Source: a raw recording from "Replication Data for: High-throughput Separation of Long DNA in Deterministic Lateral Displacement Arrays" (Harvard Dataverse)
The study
The authors drive purified, dye-stained DNA of different lengths by pressure through PDMS micropillar arrays and measure its lateral position at the outlet at different flow speeds and concentrations. There are no cells; this is passive polymer transport.

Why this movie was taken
It is one of many recordings, each at one pressure, made to build lateral outlet distributions of single DNA species at low and high concentration. Nobody chose it for what it shows, and it may be uneventful. Phage lambda DNA (48.5 kbp), 117 µg/mL, in 5x TE with 3% beta-mercaptoethanol and Pluronic, 22 °C; listed pressure 10 mbar, mean gap speed about 170 µm/s. The sample enters along one side, beside DNA-free buffer. Outlet region, 10x, 1.6 µm/pixel (field about 0.82 mm); pillar pitch about 18 µm, gaps 2.8 µm, row shift 1/50. Flow is bottom to top (inferred). Grey: widefield fluorescence of YOYO-stained DNA; pillars are unstained. 220 consecutive frames, 101.7 ms apart (100 ms exposure), 18.82 to 41.10 s of a 60 s recording; flow start unknown. Moving DNA is motion-blurred and apparent pattern motion may be aliased. Fixed contrast, gamma 0.7, light smoothing; brightness is not comparable between movies.

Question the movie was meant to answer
How is the DNA distributed across the array width near the outlet at this pressure and concentration, and does that change over time?

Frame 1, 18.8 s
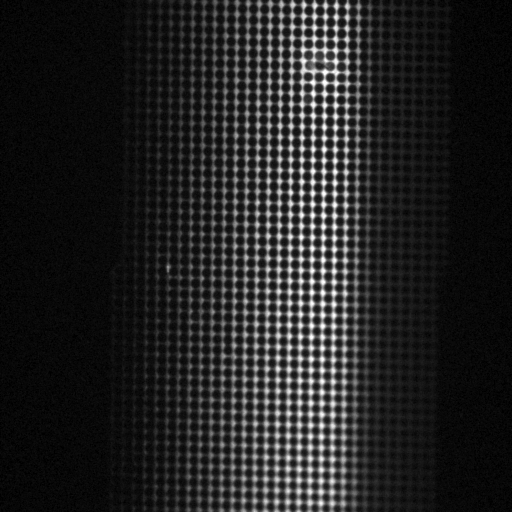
Lambda-phage DNA, a 48.5-kbp polymer that normally coils to about a micrometre, is being driven by pressure through a forest of PDMS pillars. In deterministic lateral displacement, each slightly shifted row splits the stream: small coils zigzag with the mean flow, while coils larger than a critical size (roughly 0.6 µm here, by the usual rigid-sphere estimate) are bumped along the pillar lines. DNA is soft, however, so shear can stretch it. At 117 µg/mL, neighbouring coils probably overlap and interact. The recording asks where these molecules end up across the outlet, and whether that distribution is steady.

The DNA has already reached the outlet and is unevenly spread. It is most concentrated in about six lanes right of the array's midline, thins gradually toward the left wall and drops abruptly on the right, where only a faint signal remains. This asymmetry suggests partial displacement with broad dispersion, but one frame cannot show the DNA's entry side or separate the two. The lanes along the flow are brighter than the cross-gaps, as expected for DNA carried downstream. Along each lane the DNA looks nearly even, with no obvious waves or clumps. Stained material at a few upper pillars may be trapped DNA or a pillar defect.

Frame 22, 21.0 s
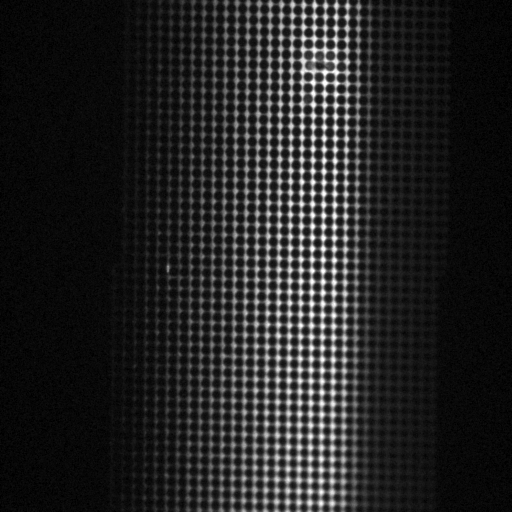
The DNA stream is in a steady state on this timescale. The six or so most concentrated lanes, the gradual decline toward the left wall and the steep drop on the right all keep their places, so DNA leaving the field is being matched by similar DNA arriving from upstream. The supply is not perfectly smooth: faint patches, a few percent richer or poorer in DNA than their lane, drift downstream at about 35 µm/s in the crowded lanes and about 50 µm/s in the dilute left lanes. This is direct evidence that the crowded DNA is moving, but in 2.1 s it advances only four to six rows, so slower change remains possible. No large wave crosses the lanes, although 100 ms blur could hide fine ones.

A bright, flow-aligned speck in the dilute left lanes stays at the same pillar, so it is not travelling freely. It is probably snagged or adsorbed DNA, perhaps an aggregate. The stained material at the upper pillars is also stationary, consistent with trapped DNA or a defect, and the lanes downstream remain filled.

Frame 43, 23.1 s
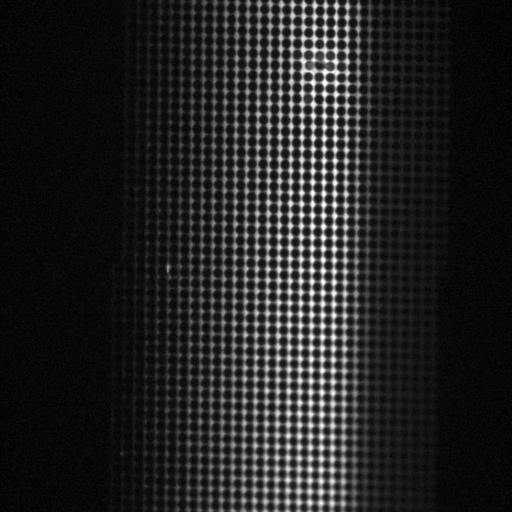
The main DNA stream remains steady. Its concentrated lanes, gradual decline toward the left wall and abrupt right edge have not shifted, so supply from upstream still balances outflow and there is no sign of a lateral rearrangement or travelling concentration wave.

A compact fluorescent object now travels through the very dilute lanes beside the left wall. Between about 21.7 and 23.1 s it advances roughly four rows downstream in nearly equal steps, about 50 µm/s. This supports the inferred bottom-to-top flow and fits the earlier estimate of an average near 60 µm/s, although one object near a wall may not represent the main stream. It is probably a DNA aggregate or unusually compact DNA, since single coils elsewhere are not resolved. It keeps to one lane, but four rows are too few to distinguish bumping from zigzagging when each row shifts by only 1/50 of a pitch.

The snagged speck farther downstream holds its pillar while this object moves, strengthening the case that it is adsorbed or hooked.

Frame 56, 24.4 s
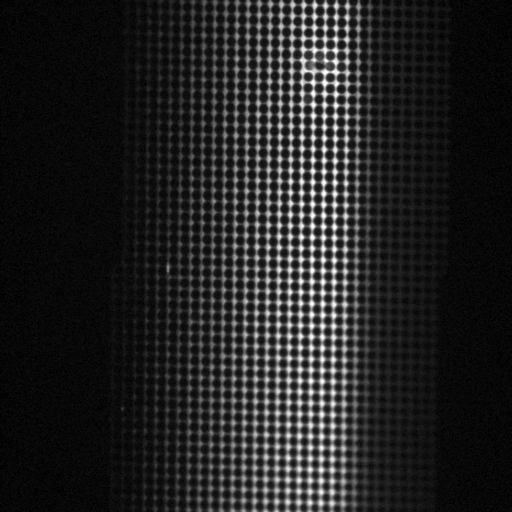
The main DNA stream remains at steady state, with inflow matching outflow: its crowded lanes, the decline toward the left wall and the steep right edge all stay in place, and only faint patches drift through them.

The compact fluorescent object beside the left wall moves on about four more rows (roughly 73 µm in 1.3 s, near 55 µm/s) without any visible pause. It therefore passes these pillars without lasting adhesion, as expected for a small aggregate or compact DNA carried by the flow. It still keeps to its lane after about eight rows, but at a 1/50 row shift that is too short to tell bumping from zigzagging.

The crowded DNA does not keep pace with it. Patches slow from about 50 µm/s in the dilute left lanes to about 35 µm/s where DNA is densest, and recover to about 50 µm/s just beyond the right edge. Overlapping coils probably make the fluid there more viscous. At 35 µm/s the crowded DNA needs about 23 s to cross the field, so the 5.6 s watched so far covers only a quarter of its transit. The snagged speck downstream holds its pillar, remaining attached despite continuing flow.

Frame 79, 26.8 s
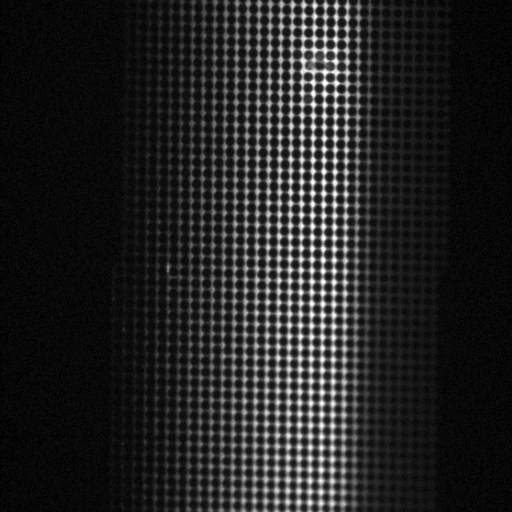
The main DNA stream stays at steady state. Its crowded lanes, the decline toward the left wall and the steep right edge are all unchanged, and only faint patches drift through them, so similar DNA still replaces what leaves. After 8 s, dilute DNA moving near 50 µm/s would have crossed about half the field, but crowded DNA at about 35 µm/s only a third, so a lasting shift in upstream supply could still go unseen.

The compact object beside the left wall advances about seven more rows in 2.4 s (near 52 µm/s), without a visible stop. After roughly 15 rows its speed has barely changed, which fits passive carriage with little adhesion. It follows its lane, as a bumped particle would, but a zigzagging one would also keep its lane for most of a 50-row cycle. Its brightness flickers from frame to frame, as expected when motion blur differs between narrow gaps and wider spaces, so there is no sign of DNA loss.

The snagged speck remains attached at its pillar, with no sign of release.

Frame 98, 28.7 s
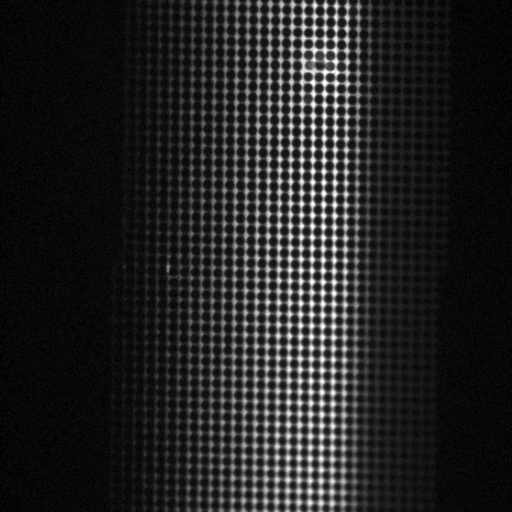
The main DNA stream is still in steady state: its crowded lanes, the decline toward the left wall and the steep right edge hold their positions, and only faint patches drift along them. After about 10 s, crowded DNA moving near 35 µm/s would have covered roughly two-fifths of the field and dilute DNA about three-fifths, so this is a longer but still incomplete test of the upstream supply.

The compact object beside the left wall advances five to six more rows (about 100 µm, near 53 µm/s) in even steps, still in its lane and with no lasting loss of brightness. By the end it reaches the step where the left wall cuts off a lane and its own lane becomes the outermost. It shows no visible slowing there so far, but what it does beyond the step remains open.

The snagged speck stays attached, so this flow is not enough to free it over this time.

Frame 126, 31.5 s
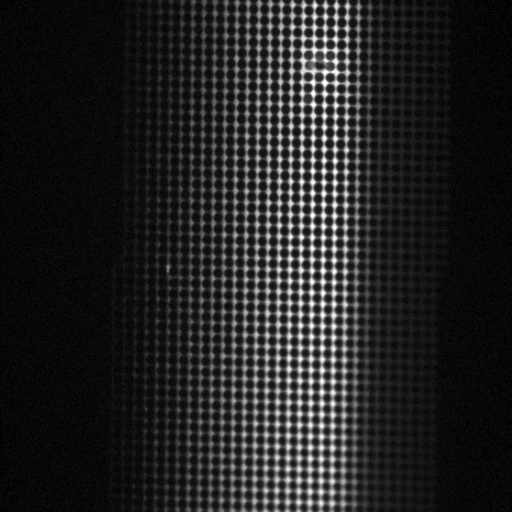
The compact object beside the left wall speeds up as it passes the wall step, from about 52 to about 80 µm/s, and stays in its lane, now the outermost. The wall ends the neighbouring lane here, so the fluid from that lane probably joins this one and carries everything in it faster. Faint patches in the same lane also move faster beyond the step, which supports a change in flow rather than a change in the object.

The main DNA stream remains in steady state. Its crowded lanes, the decline toward the left wall and the steep right edge hold their places. After 12.7 s, crowded DNA moving near 35 µm/s would have covered just over half the field.

The right edge spans about four lanes, from nearly full signal to about a tenth, and is no wider downstream than upstream. Free lambda DNA is known to diffuse at roughly 0.5 µm²/s, or about 5 µm sideways in a 23 s transit. Diffusion alone would therefore barely blur this edge across 18 µm lanes, and the broad spread toward the left probably developed farther upstream. The snagged speck stays attached.

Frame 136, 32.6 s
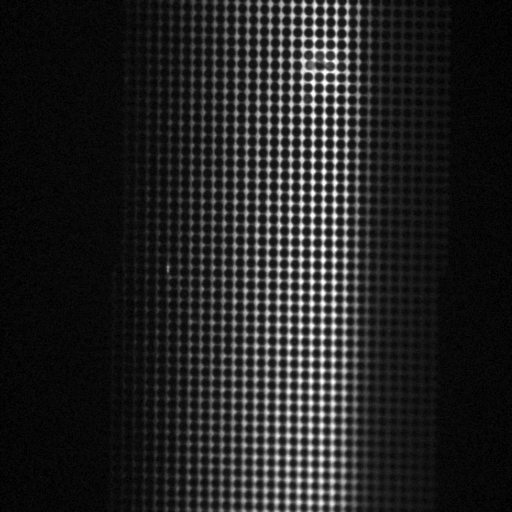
The compact object continues down the outermost lane at about 80 µm/s, adding about five rows, still with no pause or change of lane. The faster flow beyond the wall step is therefore sustained and is not a brief jump at the corner.

The main DNA stream remains in steady state. Its crowded lanes, the decline toward the left wall and the steep right edge do not move, and only faint drifting patches cross them. After 13.8 s, crowded DNA moving near 35 µm/s would have covered about three-fifths of the field.

A molecule meets a new pillar row roughly every third of a second in the dilute lanes and every half second in the crowded ones. Lambda DNA in dilute solution is known to relax from stretching in about a tenth of a second, so a lone coil could recover before the next row. At 400 µg/mL, about four times the overlap concentration, relaxation takes 1.43 s [PMC10893274]. At 117 µg/mL the crowded coils probably fall between these values, so they may stay partly stretched from row to row; single coils are not resolved, so this is a guess.

The snagged speck remains attached at its pillar.

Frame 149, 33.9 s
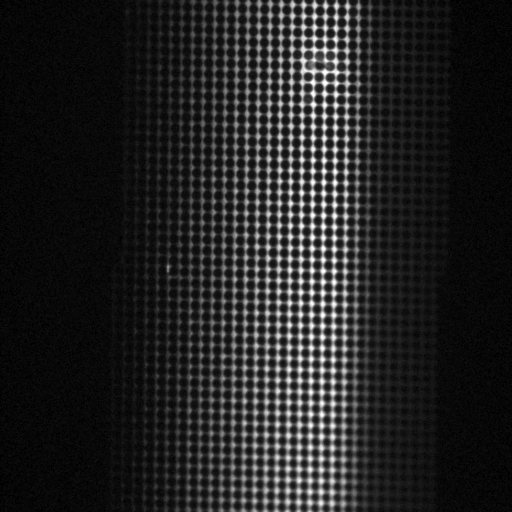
The compact object nears the downstream end of the field, moving on about five more rows in the outermost lane at close to 80 µm/s. It has now kept one lane for about 45 rows. A zigzagging particle should change lane about once in 50 rows, so this favours bumping, although one object beside a wall is a weak test.

The main DNA stream remains in steady state. After 15 s, most of the DNA in the dilute lanes has probably been replaced, since it moves near 50 µm/s, but crowded DNA at about 35 µm/s would have covered only about two-thirds of the field. The crowded lanes, the decline toward the left wall and the steep right edge are unchanged, as expected if upstream supply and lateral sorting are both steady.

Steadiness alone does not show whether the crowded coils are bumped or zigzagging. Over the roughly 45 rows in view, a 1/50 shift separates the two paths by only about one lane, less than the width of the right edge.

The snagged speck remains at its pillar.

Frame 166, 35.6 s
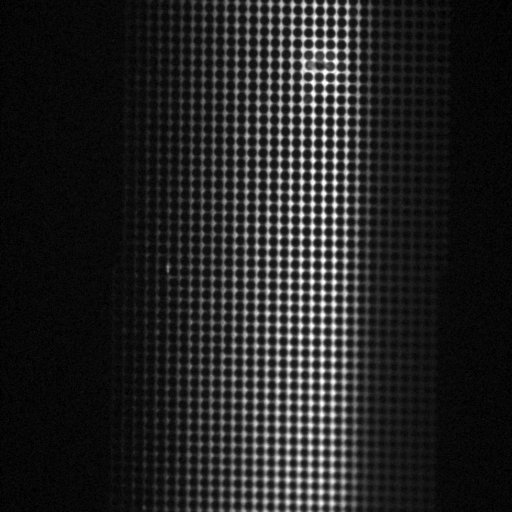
The compact object leaves the downstream end of the field at about 34.2 s. It crossed some 46 rows in 12.8 s without sticking, so this surface does not hold every aggregate or compact piece of DNA that touches it.

The main DNA stream remains in steady state. In 16.8 s, dilute DNA moving near 50 µm/s would have crossed the whole field, but crowded DNA at about 35 µm/s only about seven-tenths of it. The crowded lanes, the gradual decline toward the left wall and the steep right edge still hold their places, so replacement DNA continues to arrive with the same lateral distribution.

One cross-gap left of the crowded lanes, upstream of the snagged speck, stays slightly brighter than its neighbours throughout this interval. It does not move with the flow, so it may be a little DNA held between two pillars or a local pillar defect. The lanes beside it stay filled, with no visible blockage. The snagged speck also remains attached, and no large concentration wave passes.

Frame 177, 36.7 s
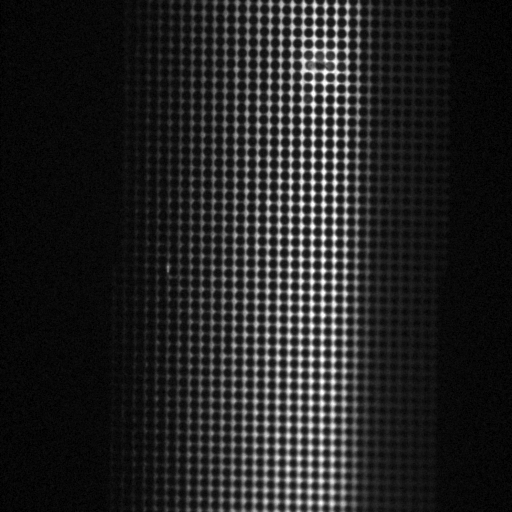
The main DNA stream remains in steady state. The crowded lanes, the decline toward the left wall and the steep right edge keep their places, and no large concentration wave passes. This 1.1 s adds about two rows of travel in the crowded lanes, bringing the test to about three-quarters of their estimated transit, so it extends the balance of supply and outflow without revealing anything new about sorting.

The snagged speck stays at its pillar, aligned with the flow. The cross-gap just upstream of it also carries a faint, stationary signal. One possible reading is DNA hooked around the pillar, with a thin part across its upstream face and an arm trailing downstream. Adsorbed DNA beside a local defect would look much the same at this resolution, and no arm visibly slides or lengthens. The slightly brighter cross-gap left of the crowded lanes is also fixed, and neither site disturbs the filled lanes around it.

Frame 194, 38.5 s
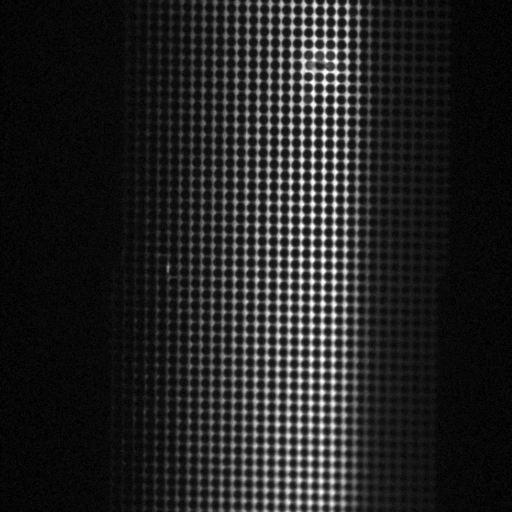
The main DNA stream remains in steady state. Its crowded lanes, the gradual decline toward the left wall and the steep right edge hold their positions, and no large concentration wave passes. In 19.7 s, crowded DNA moving near 35 µm/s would have travelled about five-sixths of the field, while dilute DNA has had time to be replaced fully. The faint points in the dilute lanes beside the left wall belong to trains of DNA-rich patches that move downstream along the lanes at about 50 µm/s; only their brightness flickers.

Beyond the right edge, the fluid keeps a weak glow that roughly halves over the last five lanes and stops at the wall, with pillars still visible as dark discs. In the nearer of these lanes, faint patches also drift downstream at about 50 µm/s, so part of the glow is probably moving DNA. Short fragments, dye in the buffer and light scattered from the crowded lanes could contribute to the rest, and this movie cannot separate them.

The snagged speck and the faint signal in the cross-gap just upstream of it remain fixed, with no sign of sliding or release.

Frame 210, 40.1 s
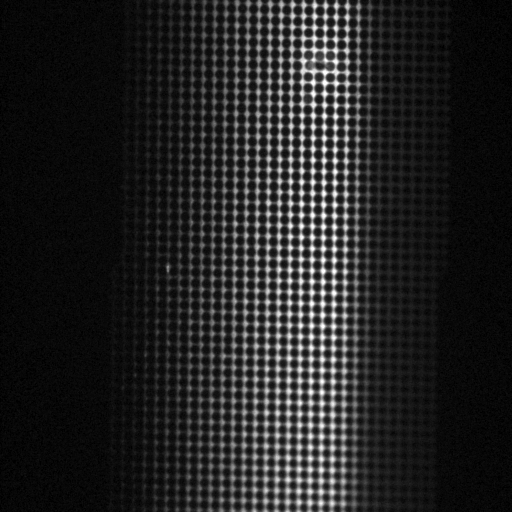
The main DNA stream remains in steady state. Its crowded lanes, the decline toward the left wall and the steep right edge do not shift, and no large concentration wave passes. By now, 21.3 s of travel at about 35 µm/s corresponds to roughly nine-tenths of the field for the crowded DNA, so the same lateral distribution is still being resupplied.

The array's geometry shows which way bumping should carry DNA. The lanes lean slightly rightward as they run downstream, but the walls lean more: at the step, the left wall cuts off one lane and the right wall opens another. Relative to the channel, and so to the mean flow, the lanes therefore run leftward by about 1/50 of a pitch per row. Bumped coils should move left, while zigzagging coils should slip to the next lane on the right. Faint patches do reappear in the lane to the right more than in the one to the left, which suggests that some DNA is not fully bumped. If the sample entered along the right wall, the steep edge marks the least displaced coils and the leftward tail the more displaced or more dispersed ones. That is a guess, since the inlet is out of view.

The snagged speck stays attached, with only frame-to-frame flicker.

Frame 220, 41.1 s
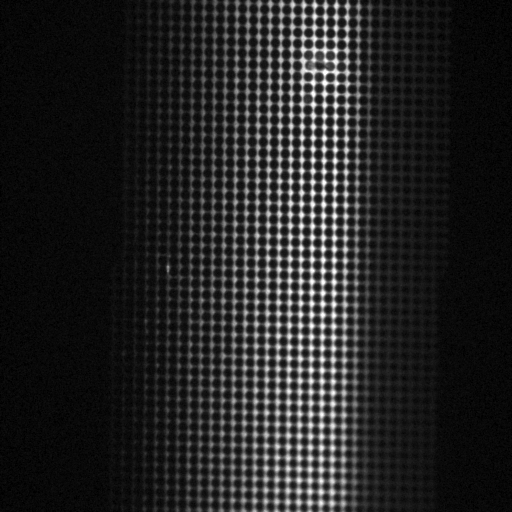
The main DNA stream ends the observed period still at steady state. The crowded lanes, the decline toward the left wall and the steep right edge hold their places, and no large concentration wave passes. This last second adds about two rows of travel in the crowded lanes. DNA-rich patches continue to move along the dilute left lanes, and the snagged speck stays attached, so it held for all 22.3 s against continuous flow.

The movie therefore shows lambda DNA leaving this region in a broad, one-sided distribution that stays constant for about 1.4 transits of the dilute lanes but just under one transit of the slower crowded lanes. Crowding is known to produce device-wide DNA waves at high concentration and high flow velocity, and these interfere with sorting in such arrays [PMC10893274]. Neither large waves nor clogging is visible at this low speed; only patches of a few percent drift past. Crowding instead shows itself as a local slowing of the flow where DNA is densest. Stretched or interacting coils that bump inconsistently probably contribute to the spread, but single paths are unresolved and sorting happened mostly upstream. Changes over minutes, and any waves finer than the blur, remain untested.

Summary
Pressure drives stained lambda DNA through offset pillar rows, which bump coils that act larger than a critical size sideways and let smaller ones zigzag with the mean flow. Lambda coils are soft, and at 117 µg/mL they probably overlap (400 µg/mL is about four times the overlap concentration [PMC10893274]), so they need not behave like rigid spheres. From 18.8 to 41.1 s the DNA stream stayed at steady state: most concentrated in about six lanes right of the midline, thinning gradually toward the left wall and dropping steeply on the right. No large concentration wave or clog appeared, but faint patches of a few percent drifted downstream in every well-filled lane. They moved at about 50 µm/s in dilute lanes and only about 35 µm/s where DNA was densest.

One compact object, probably an aggregate or compact DNA, entered beside the left wall at about 21.4 s, moved at 50-55 µm/s, sped up to about 80 µm/s where the wall step cuts off the neighbouring lane, and left the field at about 34.2 s after some 46 rows in one lane. The recording covers about 1.4 transits of the dilute lanes but just under one of the crowded lanes, so nearly all the DNA was replaced with the same distribution. A snagged speck in the dilute left lanes held its pillar throughout.

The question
The movie answers the question partly. The distribution is clear in every frame: a broad, one-sided band with its peak right of the midline, a tail to the left wall and a right edge about four lanes wide. It did not visibly change over 22.3 s: the lateral profile stayed within about 1-2% in nearly all lanes. Slower drift over minutes and waves hidden by the 100 ms exposure remain untested. Brightness is only a rough measure of DNA amount. The movie also cannot show how much of the DNA was displaced, because the inlet is out of view, single paths are unresolved and sorting happened mostly upstream.

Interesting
1. The crowded DNA moves about a third more slowly than DNA on either side. The slow lanes match the concentration peak. At 6 µg/mL and 20 mbar in the same kind of array, DNA at the peak moves about as fast as on the right flank, so crowding probably raises the local viscosity and diverts flow around the dense band. The slowing is measured; the cause is likely but not proven. Tracer beads in the same stream would test whether the fluid itself slows.

2. The DNA band has a steep right edge and a long left tail. The lanes run leftward relative to the channel, so bumping should carry DNA left. If the sample entered along the right wall, the edge could hold the least displaced coils and the tail the more displaced or dispersed ones. Patches slip mainly into the lane to their right, as zigzagging would cause, so bumping is probably incomplete. The shape and geometry are certain; the cause is a guess. Imaging the inlet, and tracking a few differently labelled coils within unlabelled DNA, would test it.

3. One DNA-like speck resisted the flow for 22.3 s, with a faint fixed signal in the cross-gap just upstream. A bright speck sits at the same place in the 100 and 1000 mbar recordings at this concentration, so the site probably holds material even in much faster flow. It may be DNA hooked around a pillar, or adsorbed DNA or an aggregate at a defect. Its attachment is certain, its form is not. High magnification and DNase would help: a hooked arm should stretch or slide, and digestion should free DNA.

